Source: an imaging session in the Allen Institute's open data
# A running mouse interrupts its own vision: saccades, halts and restarts in two visual areas

This experiment was built to surprise visual cortex. A mouse's running moved a striped pattern, and 35 times in 26 minutes the pattern briefly froze. But this mouse ran almost without pause, and as she ran her eye drifted sideways and snapped back. In those 26 minutes she made 587 of these quick eye movements, or saccades. The common kind raised the average calcium signal in primary visual cortex nearly as much as a freeze did, and it recruited many of the same neurons, though more weakly.

Cells that look like detectors of a broken prediction thus also answered a routine consequence of the animal's own behaviour. The recording held two other surprises. Primary visual cortex and its neighbour both marked the moment when motion stopped, but only the neighbour strongly marked the moment when it resumed. And a few cells fired hardest when the screen went blank.

## The circuit and the experiment

Primary visual cortex (V1) receives the retinal image through the thalamus and passes it to higher areas, among them the lateromedial area (LM). Both also receive signals about movement and arousal. One theory holds that cortex uses these signals to predict the image motion that running should cause, and that some neurons report the error. Their signature is a burst when visual flow halts during running (Keller and colleagues, 2012). A rival account says that such neurons simply prefer slow motion and are amplified by running (Muzzu and Saleem, 2021).

The mouse was a 20-week-old female, head-fixed on a disc, with no task. Her neurons, excitatory and inhibitory alike, carried the calcium indicator jGCaMP8s, concentrated in the cell body. Two-photon imaging followed 1,053 cells in V1 and 828 in LM for 72 minutes, about 11 times a second, at nominal depths near 65, 205, 325 and 400 µm. The shallowest level was already rich in cell bodies, so the true depths may be greater. Activity is given as ΔF/F, the percentage change in fluorescence, or as firing inferred from its sharp rises. A cell counts as responsive if it passed a test that about one cell in a hundred would pass by chance.

In the coupled period, running drove a grating at a typical 2.6 cycles per second. The mouse ran for 98% of this time, at a median 20 cm/s. Four kinds of interruption, each lasting 0.35 s, came 35 times apiece: a halt, a blank grey screen, and turns of the grating by 45° or 90°. Later a replay of prerecorded motion, independent of her running, contained eight of each. She also saw flashed gratings, a noise film, and small patches on grey that mapped where each cell looked.

## Halt cells prefer slow motion

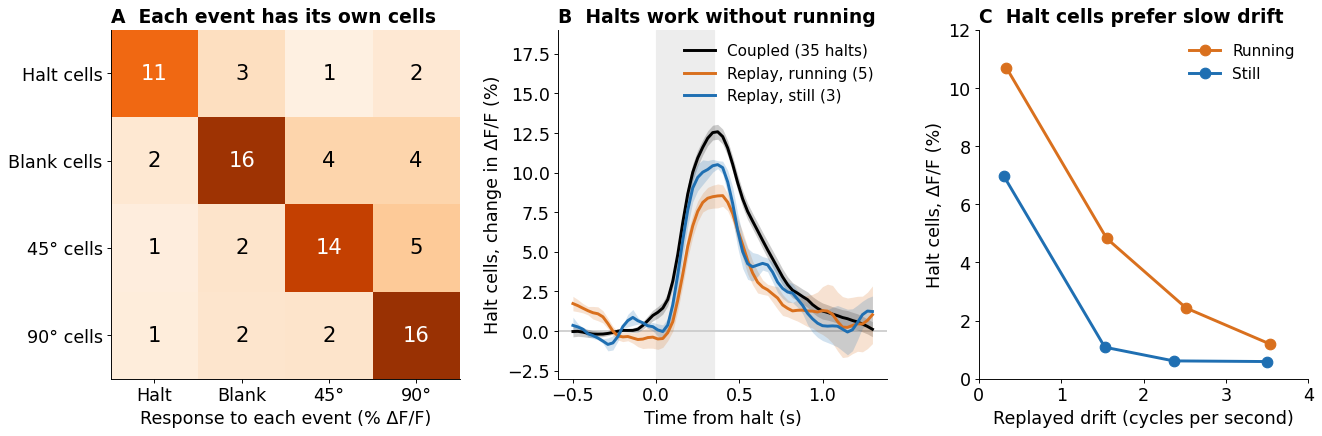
The halt excited 16% of cells, the blank 11%, and the two turns 14% and 19%. Each event also suppressed 7–14%. The excited groups overlapped only a little more than chance would give (panel A shows each group's most reliable cells). Of 824 cells excited by anything, 576 answered just one event and only six answered all four. The circuit mostly reported what had changed, with little sign of a general alarm.

The 307 halt cells did not need a broken link between running and seeing. They rose by 8.8% in coupled halts and 7.1% in replayed ones. Three replayed halts came while the mouse stood still, and these gave 7–10% (panel B). Among halt cells, 78% preferred a stationary flashed grating to a drifting one, against 47% of other cells. During replay they grew steadily more active as the drift slowed (panel C), and at intermediate drift speeds they were about four times as active during running as during rest. The likely mechanism is ordinary speed tuning: a halt hands these cells their preferred stimulus.

Some results do fit the prediction theory. The five replayed halts that came during running, the fairest comparison, gave only 6.3%, while responses to turns were undiminished in replay. Five halts are few, but coupling may add a modest extra response, as it does in mice reared with only coupled visual experience (Vasilevskaya and colleagues, 2023). And across the population, cells inhibited by faster drift tended to be excited by faster running, and the reverse (rank correlation −0.38). Subtracting seen speed from expected speed requires just this opposition, although it weakened to −0.10 when the effect of running was taken from other stimuli.

## Both areas register the saccades of running

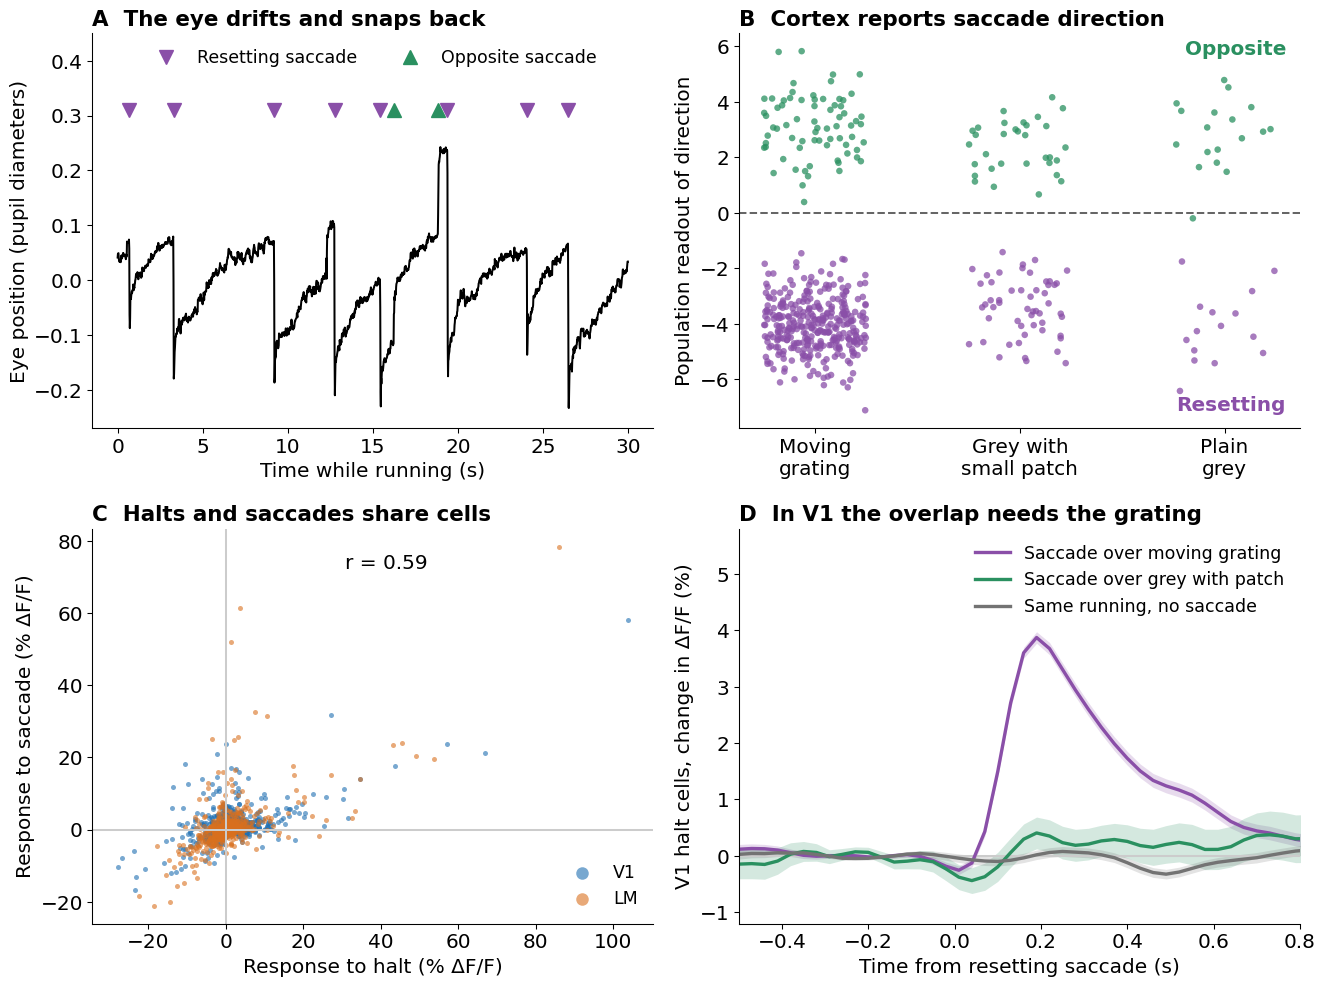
During running the eye traced a sawtooth (panel A). It drifted one way for about three seconds, then jumped back by about a fifth of the pupil's width. These resetting saccades came 16 times a minute during running, and just once in 7.6 minutes of standing still. Saccades in the opposite direction were less common.

The eye was not simply following the stripes. The sawtooth vanished when the grating drifted past a stationary mouse, and it continued, at 12 resets a minute, over the nearly blank mapping screen. There the eye drifted only a third as fast, so the stripes probably contributed. The resets were tied to her pace: 86% were followed by a gain in running speed. One guess is that running on a disc amounts to a continual turn, for which the eye compensates.

Resetting saccades over the coupled grating excited 33% of cells and suppressed 14%. In V1 at 205 µm they excited 52%. These fractions benefit from hundreds of repeats; with only 35 saccades, 12% of all cells would count as excited, close to the 16% for halts. Average V1 fluorescence rose by 1.0% after a saccade and 1.1% after a halt, although inferred firing rose only about half as much after a saccade.

A quarter of all cells distinguished the two saccade directions. The population pattern identified the direction of all 404 isolated saccades, each judged from patterns learned on the others. The same readout was right for 85 of 85 saccades over the mapping screen and 32 of 33 over plain grey (panel B). V1 and LM each did nearly as well alone.

Other work shows that the pulvinar, a higher thalamic nucleus, sends V1 a non-visual signal specific to saccade direction (Miura and Scanziani, 2022). That input is a plausible source here, and this session finds an equally legible signal in LM. A grey screen still has edges, however. Cells looking near its centre gave only 72% correct on the grey screens, against 95% for equally many cells picked at random. Part of the signal may therefore come from the screen's border sweeping across the retina.

## A saccade over a moving grating resembles a small halt

Resetting saccades excited 60% of halt cells and 28% of other cells. Across the population, responses to saccades and halts were correlated at 0.59 (panel C above), or 0.40 by rank, which discounts the few very strong cells. The correlation with responses to blanks or turns was below 0.1. Halt cells rose by 3.1% after a saccade, about a third of their halt response, and by 3.3% after a saccade the other way. Cells that halts suppressed fell by 3.3% after a reset.

The mouse slowed slightly just before a reset, which slowed the coupled grating, but this does not explain the overlap. Moments with the same running profile and no saccade left halt cells unmoved. Saccades also drove them during replay, about two-thirds as strongly, when running had no effect on the screen.

The overlap depended on the grating. Halt cells in V1 rose by 2.5% after resets over the grating and by only 0.2% over the mapping screen (panel D). Those in LM kept 1.9% out of 4.5%, but four cells supplied most of that remainder. Timing hints at two separate drives. Cells that answered saccades even on the mapping screen reached half their peak about 60 ms after the eye moved, whereas halt cells took about 110 ms, a gap shorter than one imaging frame.

A possible sequence is an early signal about the eye movement, followed by a visual response to the disturbed flow. Why saccades in both directions should mimic a stop is unknown. Perhaps any break in smooth motion briefly silences cells that prefer fast drift, and so releases the slow-preferring cells from inhibition. Whatever the cause, the cortex did not fully cancel this self-made disturbance. The two responses still differed in size: of the 33 largest bursts among halt cells, 27 followed a real halt.

## Both areas mark the stop, and LM also marks the restart

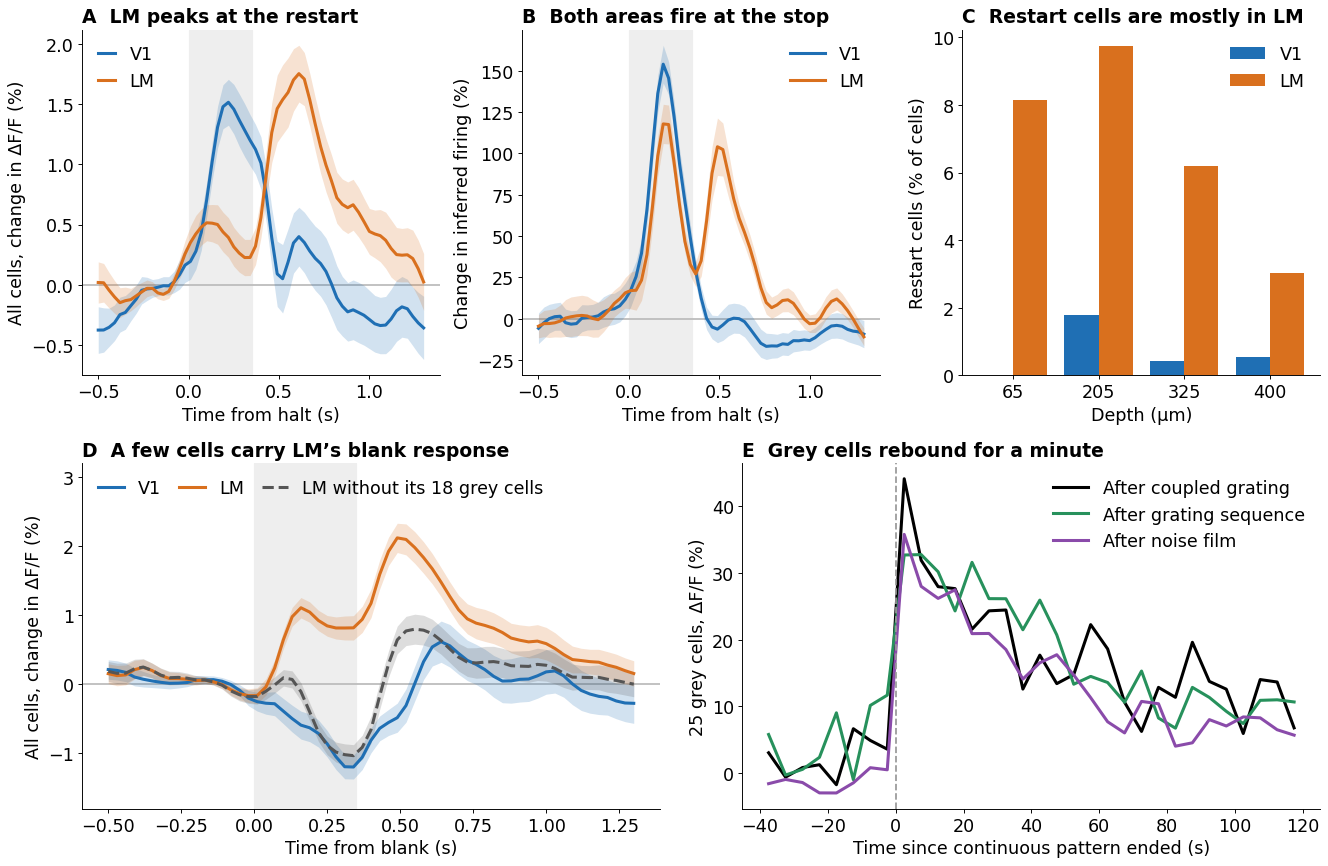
In average fluorescence the two areas seemed to take turns (panel A). While the grating was frozen, V1 rose by 1.1% and LM by 0.4%. Just after motion resumed, V1 was back at 0.2% and LM had climbed to 1.3%.

But LM did not miss the stop. Halt cells made up 20% of V1 and 12% of LM, and those in LM responded at least as strongly; falls in other cells hid them in the average. Inferred firing doubled in V1 during the halt and rose by 70% in LM. Only LM then fired a second time (panel B). Restart cells, which stepped up when the halt ended, made up 7% of LM and 1% of V1, and LM had more at every depth (panel C).

LM was not just echoing V1 after a delay, because its restart cells cared about how the motion resumed. In the coupled period, the grating jumped at the end of a halt to wherever the wheel had carried it. Restart cells rose by 12.7% after large jumps and 7.7% after small ones. In replay, where the grating resumed without a jump, they rose by 3.7%. They also rose by 9% when the grating returned after a blank.

These cells probably detect abrupt onsets and displacements, and adapt during steady drift. The jump explains only about a third of their preference for the coupled period; the rest could reflect coupling itself, or the mouse's pauses during replay. The two imaged patches also looked at places about 30° apart, so position in the visual field could contribute to the difference between areas.

## A few cells fire for an empty screen

When the grating vanished, average fluorescence fell by 0.7% in V1 but rose by 0.8% in LM. The rise in LM came from just 18 cells. Without them LM fell by 0.6%, much like V1 (panel D above). Together with seven similar cells in V1, these "grey cells" were the ones whose blank response exceeded 25%. They averaged 57%, and the typical one answered nearly every blank.

They needed no surprise. In the ordinary grey gaps between flashed gratings they held at 19% while the mouse ran, against 4% during the coupled grating. When she stood still in those gaps they dropped to 3%. Their best condition was running just after a pattern had vanished.

They also carried a trace of recent stimulation (panel E). Three times, minutes of continuous pattern gave way to a display that was grey at least half the time. Each time the grey cells averaged 30–35% over the first 15 s and sank to 7–12% in the second minute. Arousal may have contributed, but in one of the three the pupil stayed the same size as the activity decayed. The likely mechanism is inhibition by visual contrast, with a rebound that builds during long stimulation.

Of the four interruptions, the blank lost most in replay: its responders rose by 13.1% in the coupled period and 8.5% in replay. That could reflect prediction. Yet the three weak replay responses of the grey cells came either within 20 s of the continuous grating's start or while the mouse stood still. The other five reached 43–57%.

Interneurons that express the peptide VIP are known to be active during running and suppressed by high contrast (Millman and colleagues, 2020). The grey cells may belong to that class, but this is a guess, since the indicator did not distinguish cell types.

The rest of the cortex was not silent on grey either. In 83 s of longer gaps during running, overall inferred firing was 96% of its level under the coupled grating. Cells with similar direction tuning barely fluctuated together there, with a correlation below 0.01, once shared overall activity was set aside. Grey cells were more tightly linked, at 0.09, and at 0.05 between V1 and LM. Their common slow rebound explains part of this, leaving 0.06 and 0.03, which hints at a shared input.

## Running excites the deeper cells

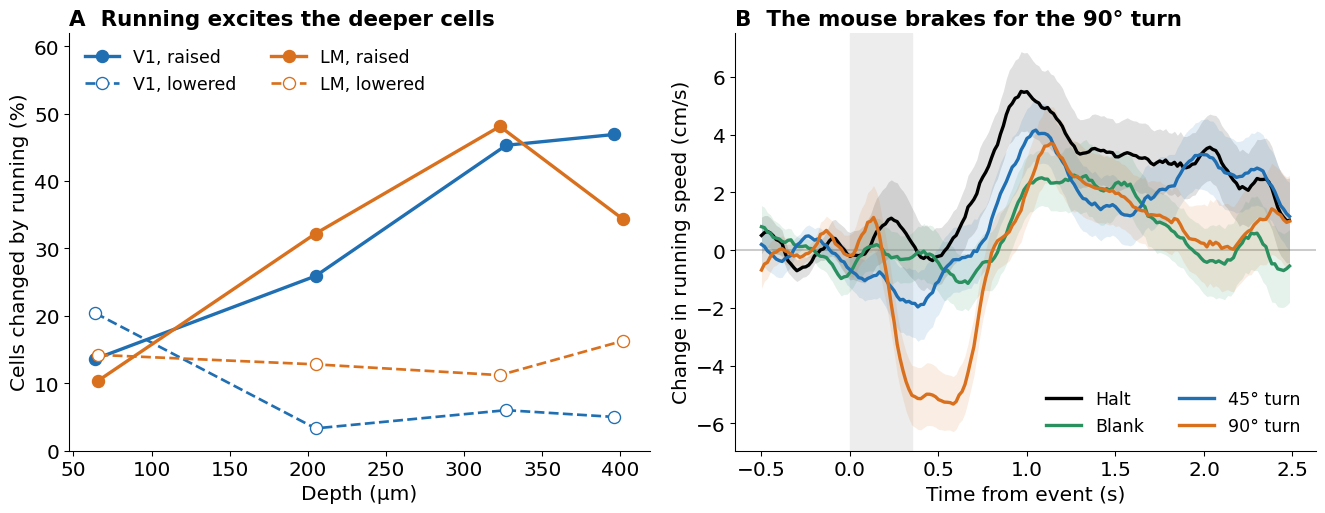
Running did not lift all cells alike (panel A). At 65 µm it raised the activity of 12% and lowered that of 18%. At 205 µm the figures were 29% and 7%, at 325 µm 47% and 8%, and at 400 µm 41% and 10%. Both areas showed this gradient. Individual cells largely kept their preference for running or rest across different stimulus periods (rank correlation 0.73). The changes appeared in fast calcium transients as well as in mean brightness, which argues against tissue movement as the cause.

Running also enlarged tuned cells' responses to their preferred gratings about 1.5-fold, at every depth, without making the cells more selective for orientation. The shallowest cells thus gained stronger visual responses with little net rise in activity. The pupil was 36% larger in area during running, so movement and arousal cannot be fully separated. Within running, however, a larger pupil added only 7–10% to tuned responses. Acetylcholine is one candidate for the gradient, since cholinergic axons signal locomotion and preferentially enhance deep-layer responses (Yogesh and Keller, 2024). This session did not test that, and it would not explain the boost to shallow cells.

## The mouse reacts, but brakes for only one event

The interruptions reached behaviour (panel B above). About a second after an event the mouse ran 3 cm/s faster on average, and her pupil area then grew by 2%. Only the 90° turn made her brake first. She slowed on 27 of 35 trials, by 5 cm/s on average, a quarter of her speed, and the slowing was half complete by 0.27 s. The halt, the classic violation of expected feedback, caused no braking.

The braking seems partly a reaction to the pattern itself. Flashed gratings near that same orientation slowed her by 1.6 cm/s with no coupling at all, while those near the usual orientation sped her up by 1.3 cm/s. A visual reflex acting on gait is a plausible cause. Because braking depended on the kind of event, later cortical activity mixes vision with the animal's own reaction. The halt response in V1 peaked at about 0.2 s, well before her speed changed.

## What this adds up to

In this one mouse, on one day, the response to an interruption of visual flow came from several distinct groups of cells. Slow-motion cells in both areas answered the stop, onset cells concentrated in LM answered the restart, and a few running-dependent cells answered the loss of contrast. A downstream area could assemble a prediction error from these parts, and the opposition between running and visual speed would help it. It would also have to discount the halt-like response that the mouse's own eyes produced every few seconds. Both areas carried a saccade signal that could serve for that job, though whether the brain uses it so remains untested.

